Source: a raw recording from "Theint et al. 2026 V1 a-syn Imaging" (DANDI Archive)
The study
Thy1-jRGECO1a mice were injected in primary visual cortex (V1) with alpha-synuclein pre-formed fibrils, which seed aggregates, or a control solution, and imaged awake through a cranial window over the following months. The authors ask how cortical alpha-synuclein pathology affects spontaneous and visually evoked neuronal activity.

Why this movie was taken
It is one of many sessions, not chosen for what it shows. Mouse 271, awake and head-fixed, 5 months after injection; fibrils or control is not stated. Two-photon imaging of upper-layer V1; jRGECO1a brightens when neurons and their processes fire and does not report aggregates. Left: fluorescence. Right: rise above baseline (dF/F against each pixel's 30th percentile), black 0% to white +88%; faint flickering grain is photon noise. By protocol, gratings in one of 8 directions were shown to the opposite eye for 1 s, with 3 s of gray between; onsets and directions are unknown. The clip is 59.6 s from a longer recording (raw frames 655-1254 of 1500, 10 Hz), 4 averaged per frame (0.4 s), aligned and smoothed; motion in depth and bleaching are uncorrected. Pixels are 1.1 µm.

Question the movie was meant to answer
Which cells in this V1 field change fluorescence during grating presentation, when, and how strongly?

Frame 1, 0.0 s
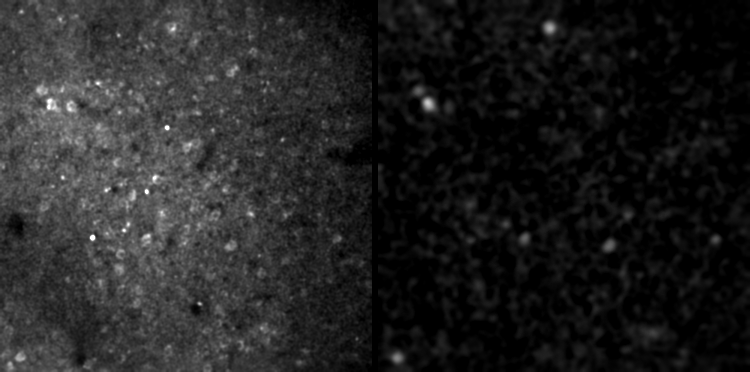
This is upper-layer visual cortex in an awake mouse, where pyramidal neurons sit in a dense mesh of dendrites and axons (neuropil). Thy1 drives jRGECO1a mainly in excitatory neurons. When a cell spikes, calcium enters through voltage-gated channels, binds the sensor and brightens it, then is pumped out over a few hundred milliseconds or more, so each 0.4 s frame blurs individual spikes. Many somata appear as rings because the sensor is largely kept out of the nucleus, and dark gaps are probably blood vessels. In mouse V1 generally, a grating drives the subset of neurons tuned to its direction and retinal position, while running and arousal also change firing. The experiment asks whether seeded alpha-synuclein pathology alters such activity, but this animal's treatment is unknown.

The network is now sparsely active. One soma in a small cluster of bright cells is well above its baseline, its neighbours are weaker, and a handful of scattered somata are moderately raised; most cells and the neuropil stay near baseline. The clip starts mid-recording, so these signals could be rising or decaying, evoked or spontaneous. Several intense, compact spots show no rise, so they are probably sensor-filled lysosomes or autofluorescent lipofuscin rather than firing cells.

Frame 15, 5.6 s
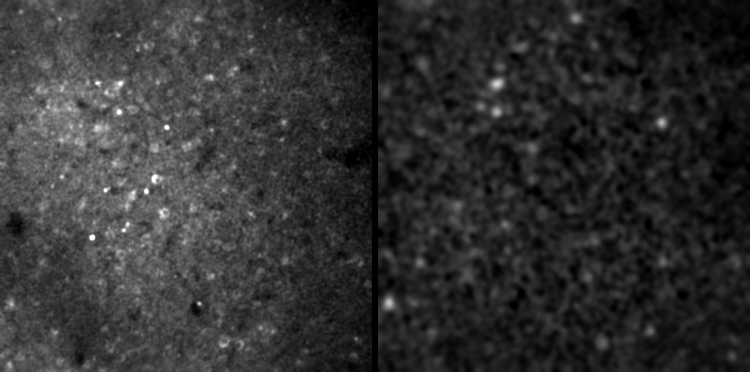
Different small groups of excitatory neurons fire in turn, each briefly. The cell that led at the start is back near baseline by 0.8 s, when almost no soma is raised. Neuropil falls below its baseline too, while compact non-firing spots keep their brightness, so this looks like a real lull rather than tissue leaving focus. At 2.0 s a central soma rises strongly but has largely decayed by 2.8 s. At 3.2 s a soma below centre jumps to the top of the dF/F scale and is near baseline by 4.0 s, when a close neighbour of the first cell fires strongly although the neuropil has dropped. By 5.6 s a different close pair leads.

Such quick returns fit short spike bursts followed by calcium clearance: in V1 of Thy1-jRGECO1a mice the signal halves in 110-180 ms on average (PMC6181368), less than one frame here. Active sets change faster than the 4 s stimulus cycle, so gratings probably do not explain every event; spontaneous firing likely contributes. The diffuse rise at 5.6 s is probably neuropil activity, because the intense compact spots do not rise with it.

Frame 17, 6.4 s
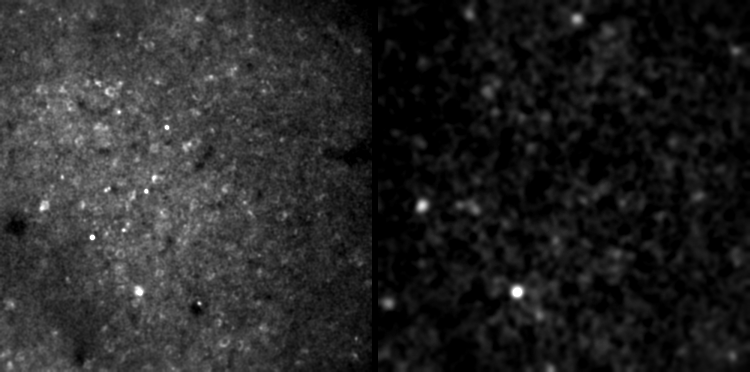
The active set turns over almost completely within 0.8 s. At 6.0 s one member of the earlier close pair strengthens sharply, a soma nearby joins it, and a scattered group rises moderately, including a cell at the upper edge. By 6.4 s most of these are back near baseline. Two other cells, quiet a frame earlier, are now strongly raised, and one reaches the top of the dF/F scale, which fits a burst of several spikes.

The co-rise at 6.0 s could be cells sharing input, whether grating-evoked or spontaneous; one such event cannot separate these. The upper-edge cell and one at the left edge fade more slowly, probably from longer firing.

The neuropil signal also drops at 6.4 s. Inert compact spots do not dim with it, so the tissue probably stayed in focus and the fall reflects less activity in dendrites and axons. The strengthened pair member looks compact at baseline yet changes, so not every compact spot is inert; most others still hold steady.

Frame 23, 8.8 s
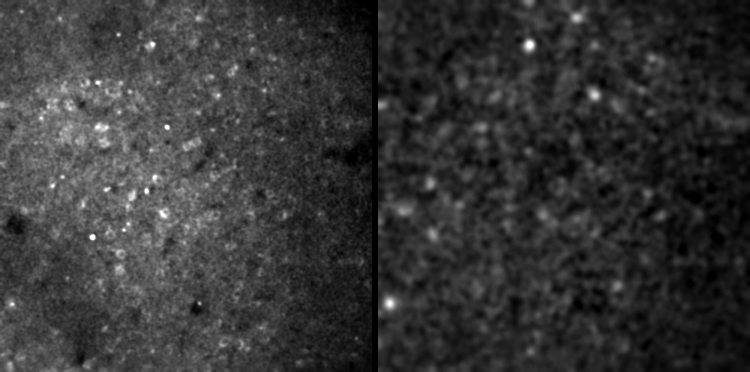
The cortex keeps passing activity between small sets of excitatory cells, but some now light up repeatedly. The two cells leading at 6.4 s stay strongly raised at 6.8 s, joined by one near the lower edge. All three are near baseline by 7.2 s, which fits short bursts followed by calcium clearance. An upper cell then rises, and a lower-edge pair flares at 7.6 s and fades.

The upper cell peaks at 7.2, 8.0 and 8.8 s, falling to about half or less between peaks. Inert compact spots stay steady through these dips, so they are probably separate bursts about 0.8 s apart, read by a sensor fast enough to fall between them. The left-edge cell, which had faded by 6.8 s, also returns at 8.0 and 8.8 s, so it probably fires in repeated bursts too.

At 8.8 s the neuropil rises across the whole field to about 11% above its average, the highest so far, along with several scattered somata. The inert spots do not brighten, so this is probably shared synaptic and axonal activity, from a grating or arousal, rather than tissue motion.

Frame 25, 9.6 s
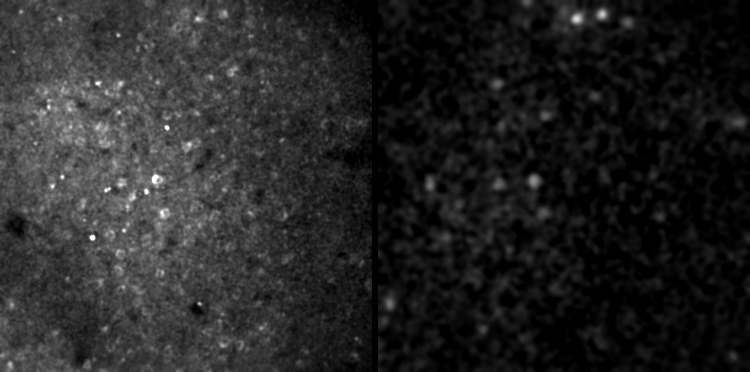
Firing passes to a new set of excitatory cells. By 9.2 s the upper cell that led at 8.8 s has fallen to less than half, as has most of the signal from a second soma nearby. A central soma jumps to the top of the dF/F scale and stands out as a bright cell body, which fits a burst of several spikes. It has fallen to a moderate level at 9.6 s as calcium is cleared.

Three neighbours at the upper edge rise together at 9.2 s; two stay strong at 9.6 s while the third fades and another beside them rises weakly. Their proximity could reflect shared input or a grating response.

The left-edge cell stays bright at 9.2 s while the upper cell fades, as expected if each is bursting on its own. The diffuse neuropil rise outlasts 8.8 s but collapses at 9.6 s. Inert compact spots do not dim at that moment, so this is probably the end of a network-wide input of about 0.8 s rather than tissue moving out of focus.

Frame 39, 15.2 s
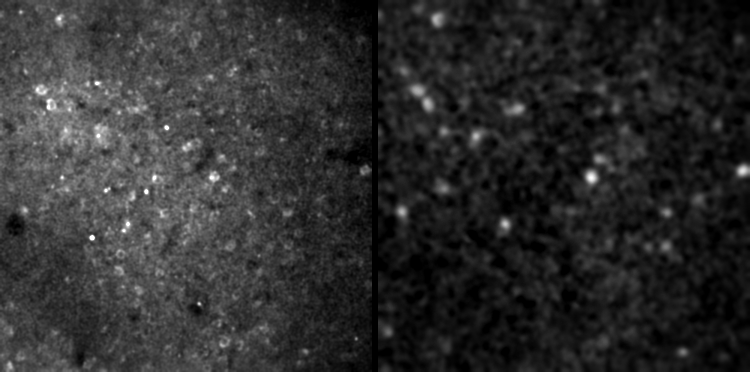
The network alternates between near silence and brief co-activation of scattered excitatory cells, with a different set each time. By 10.4 s almost every cell is at baseline. At 11.6 s the central soma rises again, together with a lower pair, several scattered cells and a slight rise of the neuropil. Most of these fade by 12.4 s, but the central soma rises again then and once more at 13.6-14.0 s, its strongest response here, with dips at 12.0 and 12.8 s. It is therefore firing in repeated bursts over about 2.5 s, outlasting its earlier single response. It is near baseline at 15.2 s, when a new group takes over: two adjacent upper-left cells now stand out as rings, as expected for cytosolic sensor, and a cell right of the central soma and another at the right edge are strongest.

Broader co-activations come with diffuse neuropil signal, which fits shared input from gratings or arousal, but without onsets neither can be assigned. The neuropil is lowest at 10.4, 12.8 and 14.4 s, while inert compact spots keep their brightness, so these quiet phases are probably real falls in activity.

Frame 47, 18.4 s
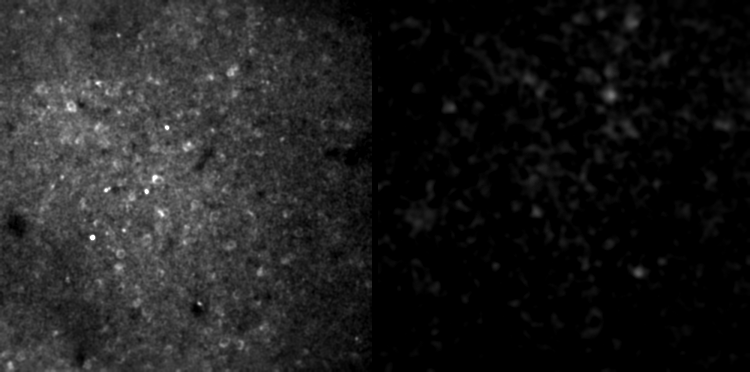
Strong firing moves through single excitatory cells in turn, rather than recruiting the whole field. One of the two adjacent upper-left cells jumps to the top of the dF/F scale at 15.6 s as its partner fades, so neighbours are not locked together; a cell in the upper-left corner reaches the top at the same time. The adjacent cell holds its peak through 16.0 s, then weakens stepwise to near baseline by about 18 s. That is slower than clearance in many other cells here, so it probably kept firing at a falling rate. A cell in the lower right half is strong from 16.0 to 17.2 s, peaking around 16.8 s, so it probably fired repeatedly; a lower-edge cell joins it but fades sooner. By 18.0 s both are quiet, and two central cells and an upper-edge pair rise.

At 18.4 s nearly every soma and the neuropil fall together within 0.4 s. This sensor can lose most of a short burst's signal in that time, and the rings and inert compact spots do not dim, so the fall is probably a real network lull. It follows those at 10.4 and 14.4 s at 4 s intervals, matching the stimulus cycle, but which bursts gratings drove remains unknown.

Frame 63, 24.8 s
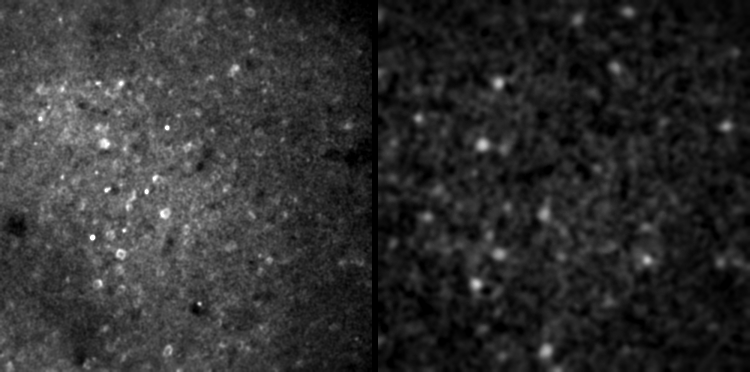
The excitatory network keeps switching between small firing groups, sinks to a deep lull, then produces the broadest co-activation of this interval. A compact cell right of centre reaches the top of the dF/F scale at 18.8 s and stays there through 19.6 s, so it probably fires for most of a second; an upper-edge cell peaks with it at 18.8 s. At 19.6 s several upper-left, upper-edge and lower-left somata are also raised. By 20.4 s the leader is only faintly raised as calcium clears, and cells mostly on the right side lead. A central soma and its weaker neighbour follow at 21.6 s.

At 22.8 s the neuropil and most somata fall together, yet an upper-left cell and the lower-left soma from 19.6 s still stand out, so some cells fire while the network is quiet. Inert compact spots dim only slightly at 22.8 s and are unchanged at 23.2 s, when the lull is deepest, about 15% below the average neuropil level, so real quiet explains it better than a focus or brightness change.

By 24.8 s about two dozen scattered somata exceed a raised neuropil, including a close neighbour of that lower-left soma. Shared input from a grating or arousal could explain this.

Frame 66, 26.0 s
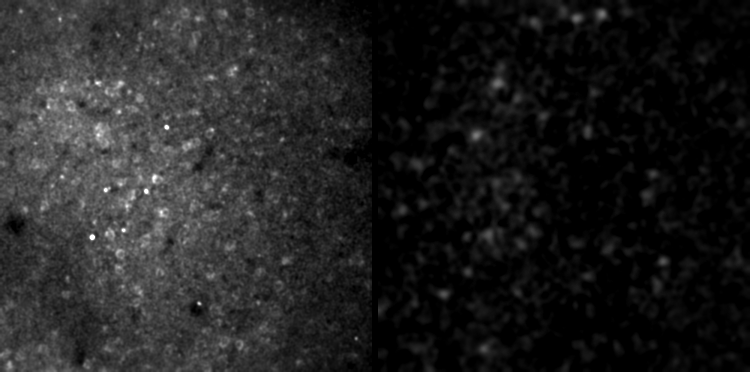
The co-activation narrows to a few strongly firing excitatory cells while the neuropil stays high, then both fall. By 25.2 s many of the raised somata have weakened, including the lower-left soma. One upper-left cell instead brightens to the top of the dF/F scale, holds through 25.6 s and is weak by 26.0 s, so it probably fired a longer or repeated burst. A left-central soma builds from 25.2 to 25.6 s, when a cell to its right joins it; both are near baseline by 26.0 s. An upper-edge cell is strong through both frames, and it and its neighbour stay modestly raised at 26.0 s.

The neuropil remains about 9% above its average through 25.6 s and then drops to just below it at 26.0 s. The two leading cells lose roughly 60-70% of their signal in that 0.4 s, which calcium clearance alone can do with this fast sensor. Inert compact spots hold their brightness, so tissue motion is not needed to explain the fall. Input shared across the network for about 1 s, then withdrawn, would fit. Whether a grating drove it remains unknown.

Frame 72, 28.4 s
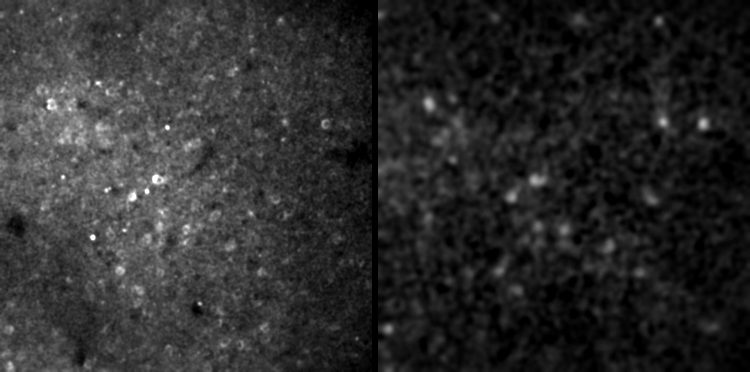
The network drops into a lull of about 1.6 s, then a few excitatory cells fire before the wider field recovers. From 26.4 to 27.6 s the neuropil sits about 11-15% below its average and nearly all somata are at or below baseline. Inert compact spots keep their brightness, so this is real quiet in dendrites, axons and cell bodies, not a dimmer image.

A left-side soma breaks through this lull at 27.2 s, with a weaker lower group. It weakens at 27.6 s, leads again at 28.0 s and is faint by 28.4 s. Its fall while neuropil stays raised fits calcium clearance after a burst.

An upper-left cell rises at 28.0 s and strengthens by 28.4 s, when a neighbouring central pair, two upper-right cells and several weaker somata join. Several now show clear bright rings, as expected for firing somata. Lulls near 10.4, 14.4, 18.4, 23 and now 26.4 s recur about every 4 s, close to the stimulus cycle. That makes pacing by the gratings plausible, though a spontaneous rhythm is not excluded.

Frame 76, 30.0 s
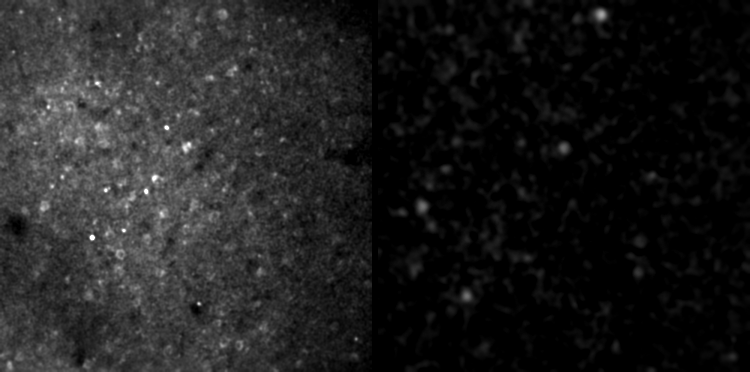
The 28.4 s co-activation ends quickly, and firing passes to different excitatory cells within about a second. By 28.8 s the upper-left leader has fallen to about a third of its signal, within what calcium clearance can do in 0.4 s. One of the central pair, one upper-right cell and two somata below the pair persist more weakly, while an upper-edge cell at the right newly leads. By 29.2 s nearly all these are near baseline although the neuropil stays slightly raised, so somatic bursts end before the input-rich neuropil does.

An upper-edge pair rises at 29.2 s, and one member stays strong through 30.0 s, suggesting sustained or repeated firing. A lower-left soma jumps from baseline to the top of the dF/F scale at 29.6 s and is moderate by 30.0 s, fitting a short burst. At 30.0 s the neuropil collapses, yet this soma, the upper-edge cell, one left soma and one above centre remain raised, so activity is sparse rather than absent.

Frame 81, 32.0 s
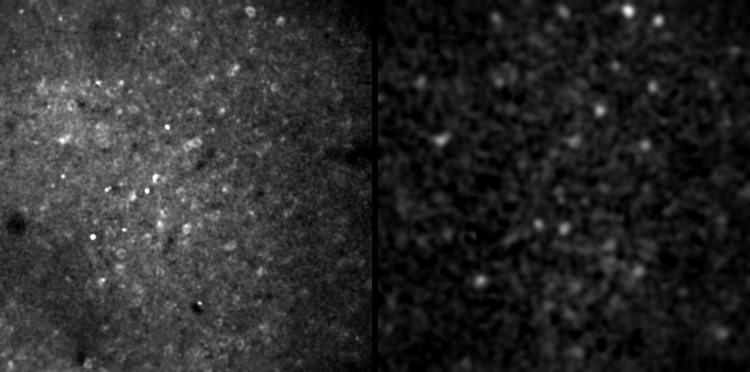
The excitatory network falls into a short lull, then recruits a new set of cells over about 1.2 s. At 30.4 s only the lower-left soma and a few others remain faintly raised, as calcium clearance would predict. The neuropil drops about 12% below its average while inert compact spots stay exactly as bright, so activity itself has fallen.

Recovery is staggered. At 31.2 s a soma below centre, an upper-left pair and an upper-edge cell rise. The soma below centre reaches the top of the dF/F scale at 31.6 s, then falls to moderate by 32.0 s as its left neighbour strengthens, which fits successive bursts. A second upper-edge cell, not the one active at 30.0 s, appears as a bright ring at 31.6 s and stays strong.

By 32.0 s about twenty scattered somata stand above raised neuropil, suggesting shared input. This broad co-activation follows the last by 3.6 s, and the lull follows the one at 26.4 s by 4 s. That repetition makes grating drive more plausible, but without onsets a spontaneous rhythm or arousal remains possible.

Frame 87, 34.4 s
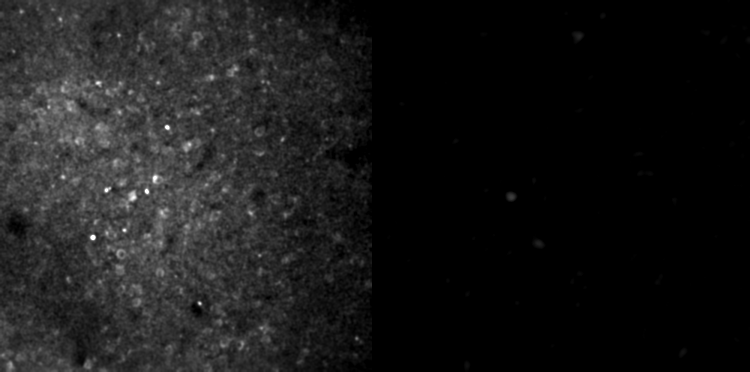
The broad co-activation hands over to successive small sets of excitatory cells, then ends in another deep lull. At 32.4 s an upper-right soma, a left soma and a lower-edge ring lead. By 32.8 s these have mostly faded, and a cell right of centre and several lower somata take over. Few remain strong at 33.2 s.

At 33.6 s two close neighbours in the central bright cluster jump from near baseline. One reaches the top of the dF/F scale and stays there at 34.0 s while its partner falls, so shared input may have started both bursts but one cell probably fired longer. A compact spot between them barely changes, favouring real calcium over a brightness artefact.

By 34.4 s even this leader is faint and the neuropil is about 13% below its average. Its fall is no faster than calcium clearance allows, and inert spots do not dim, so this is real quiet. Lulls starting near 26.4, 30.4 and 34.4 s match the 4 s stimulus cycle. Display light leaking into the detector would brighten dark vessels as much as bright tissue, yet the swings grow with local sensor brightness. Stimulus-locked network activity is therefore the better explanation.

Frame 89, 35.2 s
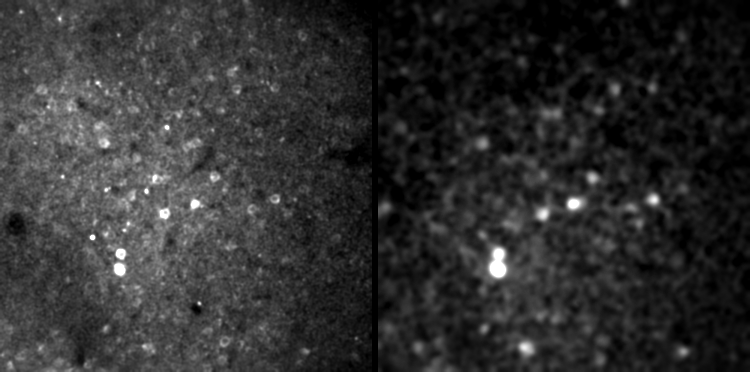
The excitatory network leaves its lull within 0.8 s into the widest somatic recruitment so far, and a touching pair of lower-left cells and a soma right of centre fire most strongly. The lower cell of the pair is already near the top of the dF/F scale at 34.8 s, while its upper neighbour is still near baseline. By 35.2 s both exceed the scale, so the lower cell probably kept firing as its neighbour joined. They could share input or one could help drive the other, but 0.4 s frames cannot show which.

Both were visible as dim rings during the lull and brighten in place, while nearby compact spots do not. That favours real calcium entry over a depth shift or field-wide brightening. The soma right of centre also exceeds the scale, and several central, right-side and lower-edge somata strengthen by 35.2 s above a raised neuropil, as expected for shared input. The previous leader is no longer prominent.

This third recovery again follows a lull near the 4 s stimulus cycle, strengthening the case for stimulus locking.

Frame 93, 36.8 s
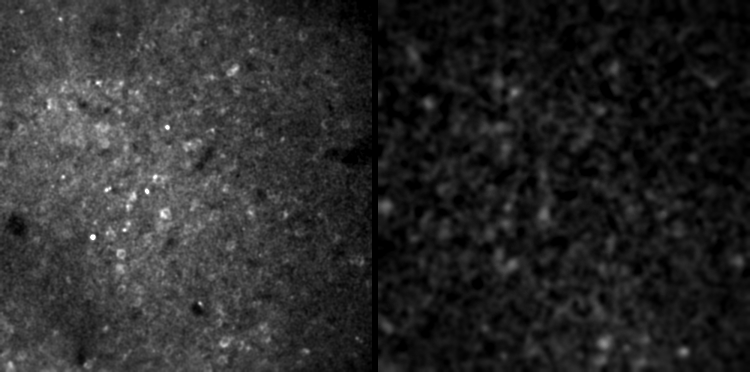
The excitatory cells end their co-activation over about 1.2 s, with firing passing to a neighbour, while the neuropil subsides more slowly. In the touching lower-left pair, the upper cell weakens by 35.6 s and is faint by 36.0 s, while the lower one stays at the top of the dF/F scale at 35.6 s and fades by 36.4 s. Both remain visible as dim rings at 36.8 s, which favours calcium clearance over loss from the focal plane. A soma just above them, moderately raised at 35.6 s, reaches the top of the scale at 36.0 s and then declines. Shared or local input could explain this sequence.

A soma right of centre holds the top of the scale through 35.6 s, three upper-right somata rise briefly then, and a cell at the lower-left corner peaks at 36.4 s and is mostly gone a frame later. By 36.8 s few somata stand out, yet the neuropil is still about 4% above its average. This is therefore not a network lull like that at 34.4 s: strong bursts have ended while weaker activity in dendrites and axons continues.

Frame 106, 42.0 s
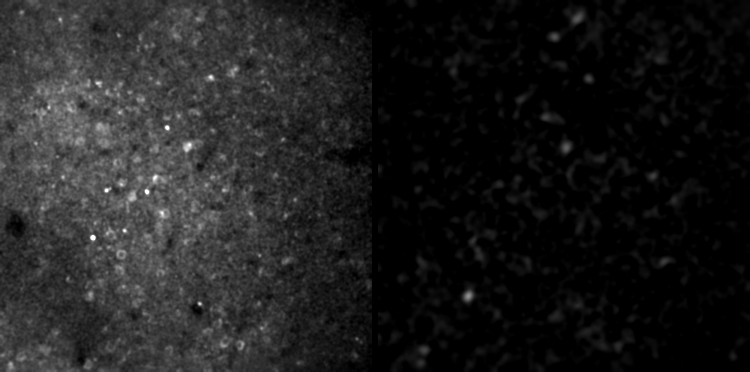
The network sinks into a shallow lull at 38.0 s, passes through sparse strong firing to a broad co-activation, then quiets again. One central soma rises modestly at 37.6 s. By 38.4 s an upper-left soma and an upper-central one near the top of the dF/F scale, and the lower cell of the touching pair rises more moderately, while the neuropil stays low, so this firing does not need a field-wide surge. At 38.8 s the soma below centre takes over.

By 39.2 s those leaders have mostly faded and about twenty other somata rise with the neuropil; a left-central and a right-central cell are strongest. This 0.8 s turnover fits short bursts and calcium clearance in different cells. Single cells lead later: a lower-central soma near the top of the scale at 40.0 s, an upper-right ring at 40.4 s, then an upper-left soma at 41.2 s.

At 42.0 s the neuropil is below baseline, yet a lower-left soma and a few others remain raised. The lulls at 34.4, 38.0 and 42.0 s, and the broad peak 4 s after that at 35.2 s, keep to the stimulus cycle, although these last two dips are shallow. No cell's response can yet be assigned to a grating.

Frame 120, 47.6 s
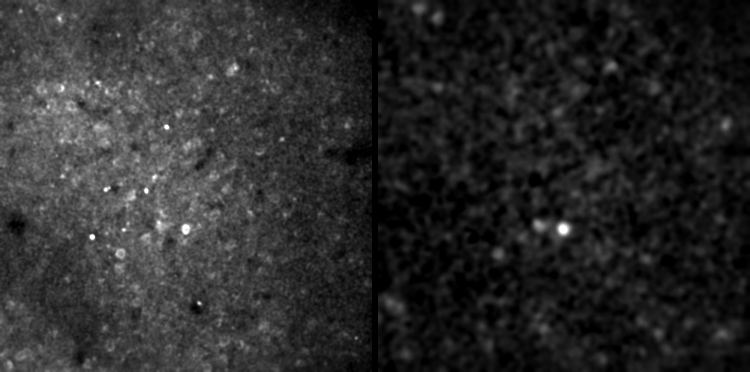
Firing moves through single excitatory cells for several seconds, the network falls into a lull, then one cell fires very strongly. At 42.8 s a ring-shaped soma right of centre, a pair below centre, an upper-right cell and a lower-left corner cell are raised, but the neuropil is only at its average level, so recruitment is modest. A soma below centre then fires strongly at 43.2 and 43.6 s and has faded by 44.0 s. Two adjacent upper-right somata follow: one leads at 44.0 s, and its neighbour reaches the top of the dF/F scale at 44.8 s. That neighbour is near baseline by 45.6 s, when a central-cluster cell and an upper-left one are moderately raised.

The lull is deepest at 46.4 s, when neuropil across the whole field is about 11% below average. By 46.8 s the lower field is recovering ahead of the upper, so regional activity probably differs.

At 47.6 s the soma below centre fires again and becomes the strongest cell, with its left neighbour moderately up, while neuropil rises only modestly. This soma also led at 31.6, 38.8 and 43.6 s. Intervals near multiples of 4 s make it a candidate for stimulus-locked firing, but its preferred grating remains unknown.

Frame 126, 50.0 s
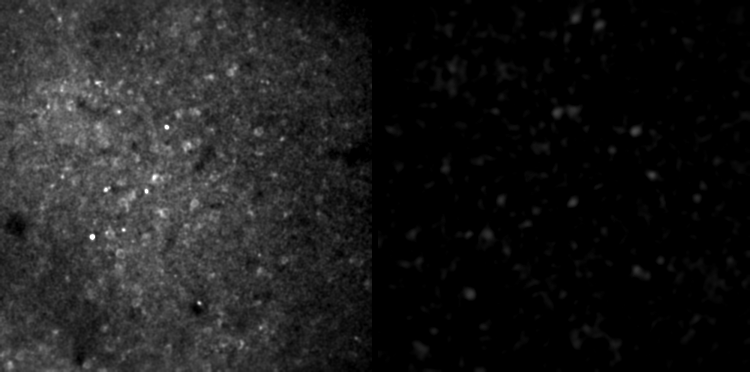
The excitatory network hands firing to another scattered set within 0.4 s, then quiets over about 2 s into another deep lull. At 48.0 s the soma below centre loses about four fifths of its signal and its left neighbour fades more slowly. Nearby rings and inert compact spots stay in place and equally bright, and this sensor's half-decay of 110-180 ms in V1 (PMC6181368) allows such a fall, so the 47.6 s burst was probably genuine and brief.

Several upper-right, right-side and lower-edge somata rise at 48.0 s above a neuropil at its highest in this stretch, which suggests shared input. Some right-side and lower-edge cells persist more weakly at 48.4 s. The upper cell of the touching lower-left pair, already moderately raised, then nears the top of the dF/F scale, weakens by 48.8 s and is near baseline by 49.2 s. Its ring remains visible, which fits a burst followed by calcium clearance.

By 50.0 s the neuropil has collapsed, leaving only faint, scattered somata. This lull comes about 4 s after that at 46.4 s and 8 s after that at 42.0 s, as stimulus pacing would predict.

